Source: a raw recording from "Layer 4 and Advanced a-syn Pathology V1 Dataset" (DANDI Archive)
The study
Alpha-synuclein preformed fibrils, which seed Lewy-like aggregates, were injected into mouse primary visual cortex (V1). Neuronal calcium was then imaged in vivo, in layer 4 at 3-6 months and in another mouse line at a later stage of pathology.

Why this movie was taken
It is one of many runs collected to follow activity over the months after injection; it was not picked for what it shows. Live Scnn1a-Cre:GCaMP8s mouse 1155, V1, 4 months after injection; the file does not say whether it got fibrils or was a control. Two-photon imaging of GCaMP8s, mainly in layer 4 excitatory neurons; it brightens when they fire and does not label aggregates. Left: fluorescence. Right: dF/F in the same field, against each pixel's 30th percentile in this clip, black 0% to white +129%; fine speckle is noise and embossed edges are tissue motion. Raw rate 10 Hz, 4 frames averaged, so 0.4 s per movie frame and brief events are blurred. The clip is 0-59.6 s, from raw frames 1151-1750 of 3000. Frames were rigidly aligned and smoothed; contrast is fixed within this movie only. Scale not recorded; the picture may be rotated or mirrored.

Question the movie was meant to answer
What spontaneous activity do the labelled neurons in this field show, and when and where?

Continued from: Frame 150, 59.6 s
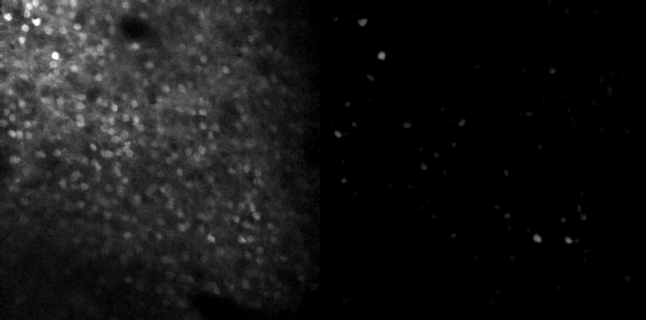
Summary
Layer 4 excitatory neurons combine thalamic and local input, and spikes admit calcium that GCaMP8s reports. Most cells stay near baseline while a changing few fire strongly. One soma leads at 0.0 s, eases from about 4 s and fades by 8 s; others lead at 6.8, 10.8 and 12 s. Overlapping activity at 14-18 s gives way to a lull: the whole field dims at 19.2 s and somata are quietest near 20.4-20.8 s, apart from one neuron that stays high. A local group is recruited at 22.0 s and mostly lapses by 23.6 s, when the first leader fires again. The most active stretch follows at about 25-31 s, with plateaus lasting seconds and scattered cells joining at 26.8-27.2 s. The diffuse signal peaks at 31.2-31.6 s; tissue motion dominates apparent turnover at 31.6-32.0 s. Another diffuse rise at 34.4-35.2 s collapses by 36.0 s. A second lull follows: the field dims at 37.2-38.4 s, and somata stay quiet to about 41 s. Sparse firing resumes, several leaders vanish at 55-56 s amid motion, and the clip ends in the deepest field-wide dimming at 59.6 s.

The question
The movie answers partly. Labelled neurons show sparse, staggered calcium transients, from abrupt, burst-like rises to plateaus lasting seconds, throughout the field and minute. At any time roughly 5-20% of the 241 followed sites, chosen because each was active at some point, are clearly raised: most at 25-31 s, fewest at 20.4-20.8 s and near 40.8 s. The diffuse signal swings separately, from about 14% below to 13% above baseline, with peaks at 11.6-12.0, 22.4-22.8 and 31.2-32.4 s and lulls at 19.2-20.0, 37.2-38.4 and 59.6 s. Bright areas, dim areas and even the dark gap share these swings, and similar ones occur in another run of this mouse and in two other mice, so they may mix neuropil activity with optical or blood-volume effects. No clear field-wide synchronous burst appears. Motion (22.0-24.0, 31.6-32.0, 55.2-56.8 and 58.4-58.8 s) weakens faint readings, and averaging hides exact spike timing. Without group identity, behaviour or an aggregate label, neither cause nor pathology can be assigned.

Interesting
1. Leaders recur. The soma that leads at 0.0 s fades, then is strong again from 23.6 to about 33 s; another fires strongly at about 11.6-14.8, 41.6-42.8 and from 48.4 s; a third at 27.2-33 and again at 58.4-59.2 s. A subset may be more excitable or better driven. Confidence is moderate, since one minute is short and overlapping cells could mimic recurrence. Tracking registered cells across the full run and sessions, against shuffled event times, would test it.

2. Diffuse signal and somatic firing dissociate. The diffuse signal peaks at 22.4 s when few somata are active, and at 37.2 s the field is 10% below baseline while many somata stay raised; across the clip the two are only weakly correlated (about 0.26). In layer 2/3, neuropil is likewise far more coherent across space than cell firing (PMC5519560), but even calcium-insensitive GFP changes with locomotion (PMC12119086). Confidence is moderate for the dissociation, low for its cause. Simultaneous locomotion and pupil recordings, plus a calcium-independent reference fluorophore, would help.

3. A thin process brightens with its apparent soma at 11.2-12.0 s, loses over half of its signal by 12.8 s while the soma keeps most, and brightens weakly again when the same soma fires at 48.4 and 51.2 s. The repeats support a real connection; faster clearance in thin processes could explain the difference. Confidence is low, as the signal is near noise; faster volumetric imaging of sparsely labelled cells would test it.

